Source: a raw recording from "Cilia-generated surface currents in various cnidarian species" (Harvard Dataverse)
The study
Live cnidarians of many groups (corals, anemones, corallimorpharians, zoanthids, octocorals, hydrozoans, scyphozoans, cubozoans, a staurozoan) were filmed after a concentrated suspension of fluorescent beads was applied, to trace any water movement along the body surface. There are usually three specimens or colonies per species; no treatments or controls are recorded.

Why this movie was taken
It is one of three Cladonema specimens in this survey. Cladonema is a hydrozoan with polyp and medusa stages; the stage filmed and the animal's orientation are not recorded. Beads (1-5 µm) are bright dots, clumps or clouds, and discs when out of focus; glow enlarges them. Cilia are not labelled and no tissue stain is recorded. Single-panel, magnified colour video under red fluorescence lighting; the round black border is the edge of the optics. The excerpt covers 12.0 to 32.0 s of a 132 s video, chosen for a steady view: 300 frames, 0.0667 s apart (one in two kept), shrunk 2.25x, margins cropped. Scale and time of bead application are unknown. Beads can also move by sinking, leftover flow or the animal's own movements, and can stick in mucus; whole-view shifts and focus or brightness changes can come from the camera or operator.

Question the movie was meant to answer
Do beads move along the animal's surface, and if so where, in which direction and how steadily?

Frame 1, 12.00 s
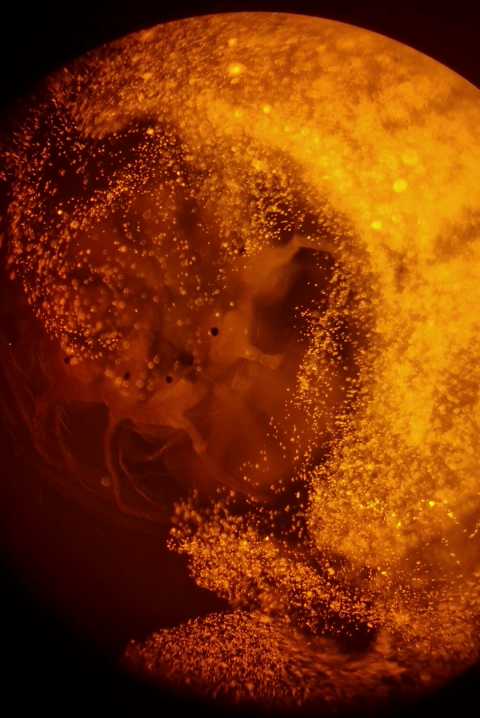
This is most likely the medusa stage of Cladonema: a transparent bell whose margin carries dark, round eyespots (ocelli), each normally set on a tentacle bulb. Four or so dark spots lie in and beside the pale folded tissue, and slender tentacles, apparently branched, spread from that region. The paler folds in the middle could be manubrium, canals or folded bell wall; I can't separate these here.

In Cladonema generally, striated muscle under the bell drives swimming pulses, while adhesive tentacle branches let the animal rest attached between bouts. Cnidarian epithelial cells commonly bear a single cilium, so the surface could also move water without muscle. The beads test this: ciliary transport should give steady, directed drift hugging the tissue, whereas pulsing should give brief, body-wide surges.

At this moment the medusa is beside a dense bead cloud that flanks one side, while the water around the tentacles is almost clear. Scattered beads overlie the bell, some sharp and some as defocused discs, so they sit at different depths and not all need be touching the surface. The bead-poor zones over the body may reflect the bell's volume excluding suspension, or uneven application. One frame cannot show contraction or flow.

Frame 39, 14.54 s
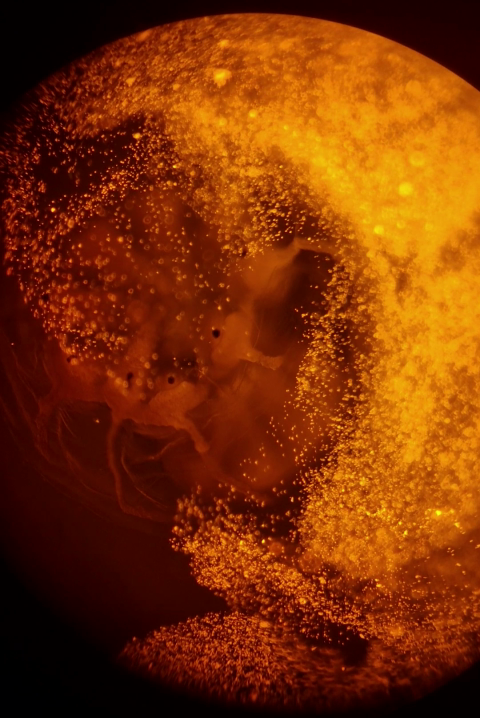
The medusa makes a small, reversible body movement and then begins to draw water toward its margin. Over the first 0.9 s, fold lines in the bell soften, and the ocelli, nearest tentacle bases and pale fold all shift together by roughly a tenth of the spacing between neighbouring ocelli, while beads along the far rim of the bell move outward the opposite way. Because opposite sides spread apart, this is the body deforming rather than a camera shift. From about 13 s the tissue drifts back, and by 14.5 s the central ocellus has recovered more than half its excursion.

Water reverses with it. Beads over the bell beside the dense cloud first move away from the margin, then from about 13.5 s run toward it, faster and faster. In Eutonina, another hydromedusa, water leaves the bell during contraction and passes round the margin into the bell cavity during relaxation (PMC6784291). An expulsion or recoil followed by refilling would fit here, but I can't tell which phase began before 12 s.

The surrounding cloud also creeps along the bell regardless of this reversal, so some leftover flow is present too. Ciliary transport is not established.

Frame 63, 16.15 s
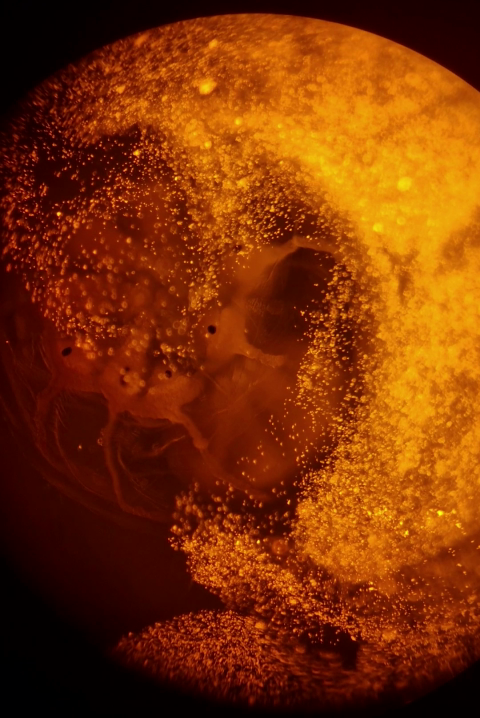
The medusa shows no new pulse, yet water now converges on its margin from two sides. A tongue of beads leaves the dense cloud and lengthens over the bell toward the ocelli, reaching close to the central ocellus by 16.15 s, and its beads never reverse. From about 15.3 s, beads over the other flank also stream along the margin toward the same place, at roughly a third to a half of the tongue's speed. Beads between the pale fold and the dense cloud hardly move.

Two currents meeting head-on need a place where water leaves the surface, as at an inflow opening. Suspension sinking down the bell, or flow left from application, would not readily drive beads from opposite sides to one spot.

The tissue is still changing shape: the ocelli drift back past their starting positions, and the hollow beside the pale fold widens steadily. Slow relaxation of the bell, refilling its cavity, could therefore be sucking water in, and is a strong candidate because the flow is at its fastest now. Cilia could add to it. Sharp and blurred beads mix within the stream, so I can't tell whether it hugs the epithelium.

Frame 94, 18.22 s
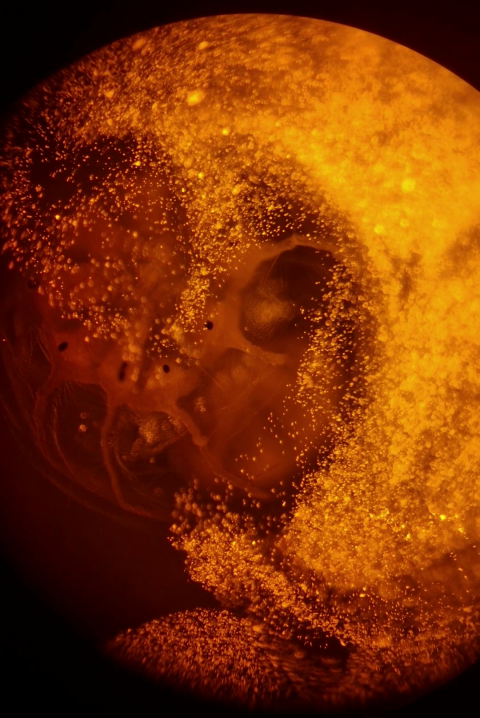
The medusa keeps drawing water into one spot on its margin, between the central ocellus and its neighbour. The bead tongue narrows and thickens until, by about 17.2 s, it passes the central ocellus, while beads over the far flank stream along the margin and meet it head-on. Their paths close on a single point, so water must leave the plane of view there. Tentacles nearly hold still and the ocelli creep only slightly, so there is no new pulse.

From about 17.2 s, glows brighten in the hollow beside the pale fold and between the tentacle bases, where blurred bead discs also appear. Beads are probably passing the margin into deeper water, most likely the bell cavity. Refraction of the bright stream by the clear bell could contribute, and I can't follow single beads inside.

Convergence from opposite sides favours suction into an opening over sinking or leftover flow. The inflow has slowed by about a third to a half since its peak near 15.5-16 s, while the fold beside the hollow is still drawing back. That decline fits a relaxing bell refilling after its movement, though it doesn't exclude cilia.

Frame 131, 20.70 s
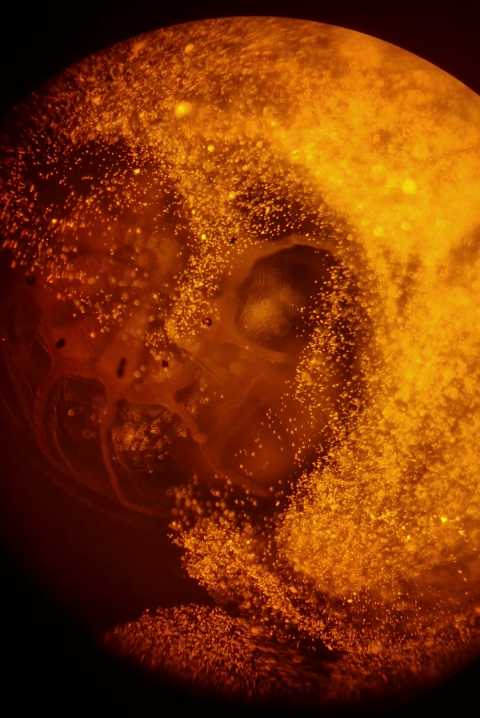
Water keeps flowing toward one point on the margin of the quiet medusa, and it now shows its speed profile. One bright bead travels down the stream without reversing and covers roughly twice as much distance per unit time by 20.7 s as at the start, as it enters the narrow neck. Speeding up there fits converging flow. Beads over the far flank still run along the margin to meet this stream, but more slowly than before, and that flank is thinning as they leave.

The stream's tip stays beside the central ocellus despite supply from both sides, and more blurred beads appear between the tentacle bases. Beads are therefore probably turning deeper past the margin, most likely into the bell cavity, though some may be collecting at the tip. A focus change around 19.5-19.9 s alters which beads look sharp, so depth is still uncertain.

The inflow is now about half its early peak, and the hollow beside the pale fold has almost stopped widening. The two decline together, as expected if relaxation of the bell drew in much of the water. What still flows could be the tail of that refilling or steady ciliary pumping; no cilia are visible.

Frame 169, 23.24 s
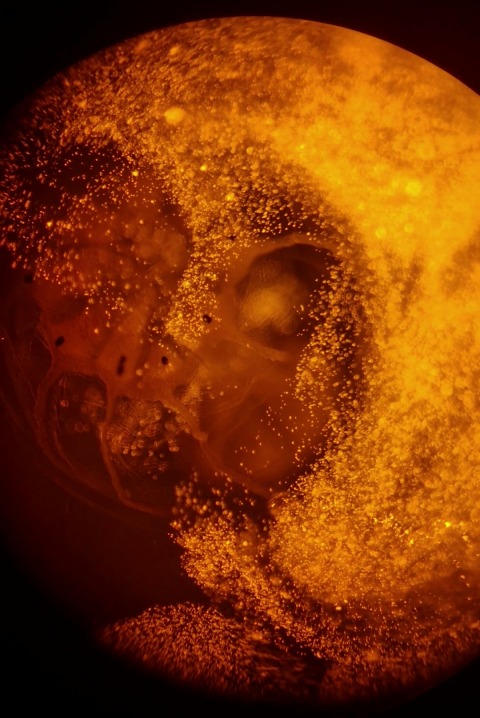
The quiet medusa keeps drawing water toward its bell margin, and a single particle now traces the route almost to its end. The bright bead followed earlier runs down the narrow stream without reversing, fastest in the neck, reaches the tip beside the central ocellus by about 22.4 s, and then can no longer be picked out. Beads from the far flank still arrive from the other side, though few remain there. The tip hardly advances, while blurred discs near the tentacle bases shift and become more distinct, with more speckle beside the nearest base. Together these suggest that beads turn deeper past the margin, probably into the bell cavity.

The inflow has stopped slowing and holds at a little under half its early peak. The ocelli creep only slightly and the hollow stays about the same width, so I see no pulse or obvious reopening to drive this remainder. Cilia are a good candidate for it; continued slow change in bell shape is another.

The dense cloud also slowly spreads past the bell's lower flank, and a large clump upstream drifts toward the stream. Settling or leftover flow may carry beads to the inlet, but would not make currents from opposite sides meet there.

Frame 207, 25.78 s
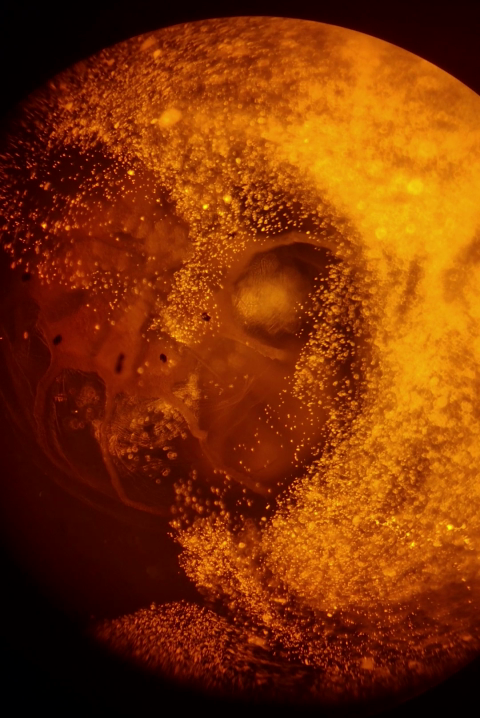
The quiet medusa is still drawing a convergent stream toward its margin, and the current now shows a strong velocity difference between neighbouring beads. One bright bead runs down the stream toward the neck without reversing, drawing level with a second bead that scarcely moves. The two are probably at different depths, or the slower one is held near the bell surface, so fluid is being sheared past the tissue rather than the whole view sliding.

The stream's tip still ends beside the central ocellus, while bead discs near the tentacle bases stay conspicuous and the glow in the hollow brightens and spreads. This fits beads accumulating deeper than the margin, though focus, or light scattered through the clear bell, could add to the glow.

The ocelli creep only slightly and no pulse appears, so cilia remain plausible. The dense cloud, however, slowly advances around the lower flank and covers a pale bit of tissue there; that broad spread looks more like settling or leftover flow, which could also feed the stream.

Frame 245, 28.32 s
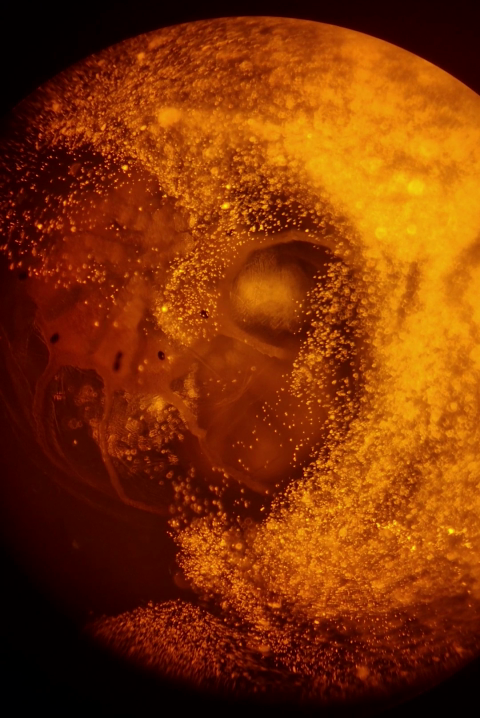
The quiet medusa still feeds water toward its margin, and one bead now traces how the current changes along its path. The bead followed into the neck speeds up to about twice its starting pace, passes the narrowest part around 26.7-27 s, then slows by roughly a third as the stream broadens beyond, never reversing. A fairly continuous current squeezed between body contours should behave this way, although a change in the bead's depth could contribute. The slower bead beside it barely moves, so shear persists.

The stream's tip stays near the central ocellus, while blurred discs between the tentacle bases become more conspicuous, including in the next pocket along the margin. Water is probably carrying beads past the margin and spreading them beneath it, though I can't see the crossing.

The ocelli and nearby surface beads creep together only slightly, with no pulse. Sustained ciliary pumping remains plausible, but the speed peak reveals the channel's shape rather than its motor; settling or leftover flow through the same neck would also accelerate there.

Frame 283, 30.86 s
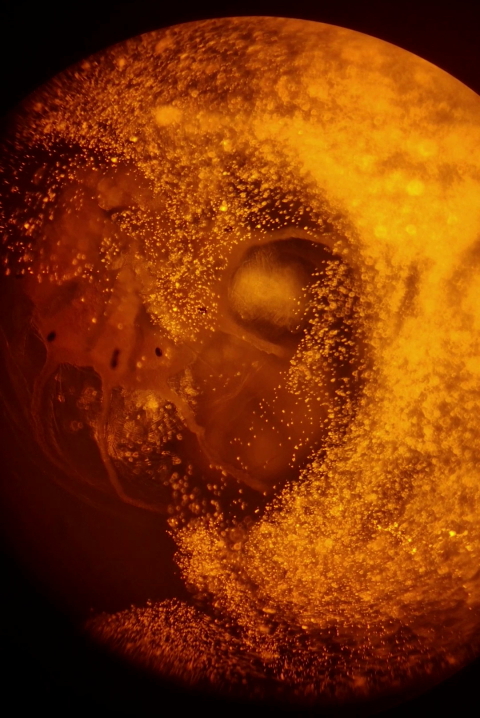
The medusa ends its quiet spell with a quick local contraction: the lobed tissue bordering the stream's neck pulls away from it, and water fills the space left behind. Just before this, the bead followed through the neck reaches the stream's tip and swells into a blurred disc that fades within about a quarter of a second near 28.5 s, as a particle would on plunging out of the focal plane. This is the most direct sign yet that water turns deeper at the margin.

The lobe keeps its rounded edge until about 29.7 s. By 30.0 s that edge is breaking up and nearby beads blur into short streaks pointing toward it; by 30.5 s the tissue has folded back around a dark cleft. Beads over the bell's far shoulder also surge away and swirl, so the disturbance reaches beyond the lobe. But the ocelli shift only slightly, the tentacles hold and beads beside the dense cloud barely move, so this is neither a full swimming pulse nor a view shift. Muscle is the likely motor, given the speed, but I can't tell whether the lobe is manubrium or folded bell wall.

The surge is displacement flow, not evidence of cilia. The neck's wall is mobile tissue, so slower, unseen movements could have helped drive or shape the steady stream.

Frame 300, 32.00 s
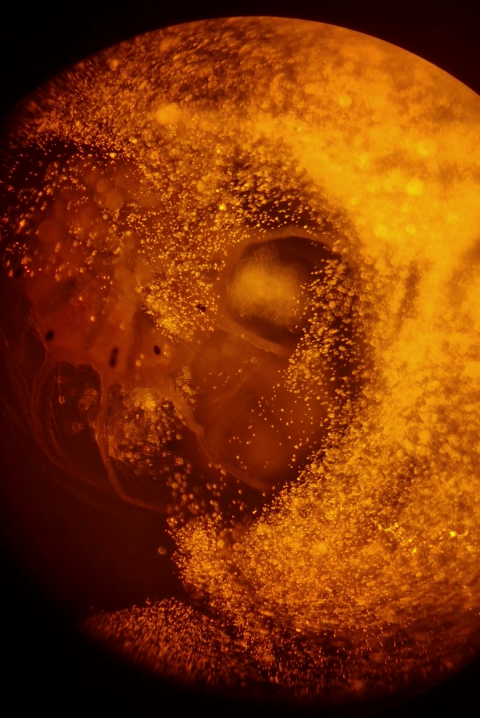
The medusa is settling after its local contraction, and the withdrawn lobe recovers only a little. Its dark cleft softens and shrinks between about 31.2 and 31.6 s as beads move into and across it, and the rounded tissue above swells slightly. The lobe does not regain its old outline, so this is slow relaxation or refilling rather than the elastic rebound expected of a full bell pulse. Tentacles and the pale fold nearly hold still, and the ocelli creep by no more than before.

The stream survives. Beads still run down the former neck only a little more slowly than before the contraction, and beads feeding it from the cloud move about twice as fast, so the wider channel now carries a broader current. Some beads drift sideways or swirl toward the space the lobe left. The tip gains no ground beside the central ocellus, as expected if water keeps leaving the surface there.

Over these 20 seconds, water ran steadily toward one point on the margin for many seconds without a full swimming pulse, at first from both sides. Refilling of a relaxing bell explains the strong early inflow best; cilia or slow tissue movement could sustain the later flow, and the motor remains unresolved.

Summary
The animal is probably a medusa, with ocelli marking tentacle bulbs along its bell margin. In hydromedusae, swimming muscle expels water and relaxation refills the bell; ciliated epithelia could move water between pulses. From 12 to 14.5 s the body made a small, reversible movement that carried margin, tentacle bases and pale fold together. From about 13.5 s water reversed and ran toward the margin: a tongue of beads from the dense cloud and, from about 15.3 s, beads from the opposite flank met at one point beside the central ocellus. Inflow peaked near 15.5-16 s, fell to under half by about 22 s as the hollow beside the fold stopped opening, then held steady until the contraction. One followed bead blurred and faded at the meeting point, and beads and glow built up between the tentacle bases and in the hollow, so water almost certainly turned deeper there, probably into the bell cavity. From about 29.8 to 30.5 s a tissue lobe withdrew quickly, probably by muscle; the stream continued, broader. "Quiet" needs qualifying: the margin kept deforming, its ocelli moving about a quarter to a third of their spacing relative to the pale fold, which itself shifted.

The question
Yes, in part. Beads move along or just above the bell toward one point on the margin, in a main stream that kept its direction for at least 15 s (16.15, 23.24 and 28.32 s) and a weaker opposing one that faded as its flank emptied. Beads between the fold and the dense cloud hardly moved. Contact with the epithelium isn't shown. Convergence from opposite sides argues against settling or leftover flow as the main motor. The early rise and fall fits refilling of a relaxing bell; the later steady flow could be cilia or continued slow deformation.

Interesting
1. The medusa seems to aspirate water through one small inlet. In a second Cladonema specimen from this survey, a converging stream built a bead plume inside the bell, brief pulses drove it out, and inflow resumed and weakened over about 10 s. Confidence is high for the sink, moderate for refilling as its main cause. Measuring bell volume alongside inflow, with and without muscle relaxants, would test it.

2. The flank near the ocelli loses most of its beads (about 80 to under 10 counted, 14.54 to 28.32 s) because they run along the margin into the same sink. Confidence is high for the movement; whether beads stay inside the bell is less sure. Sparse beads tracked in three dimensions would show their fate.

3. One lobe withdraws while tentacles and ocelli hold, suggesting local muscle control apart from full swimming, although beads over the bell's shoulder also surge. It might be a response to beads or manubrium behaviour. Confidence is moderate for contraction, low for purpose. Calcium imaging and bead-free controls would help.

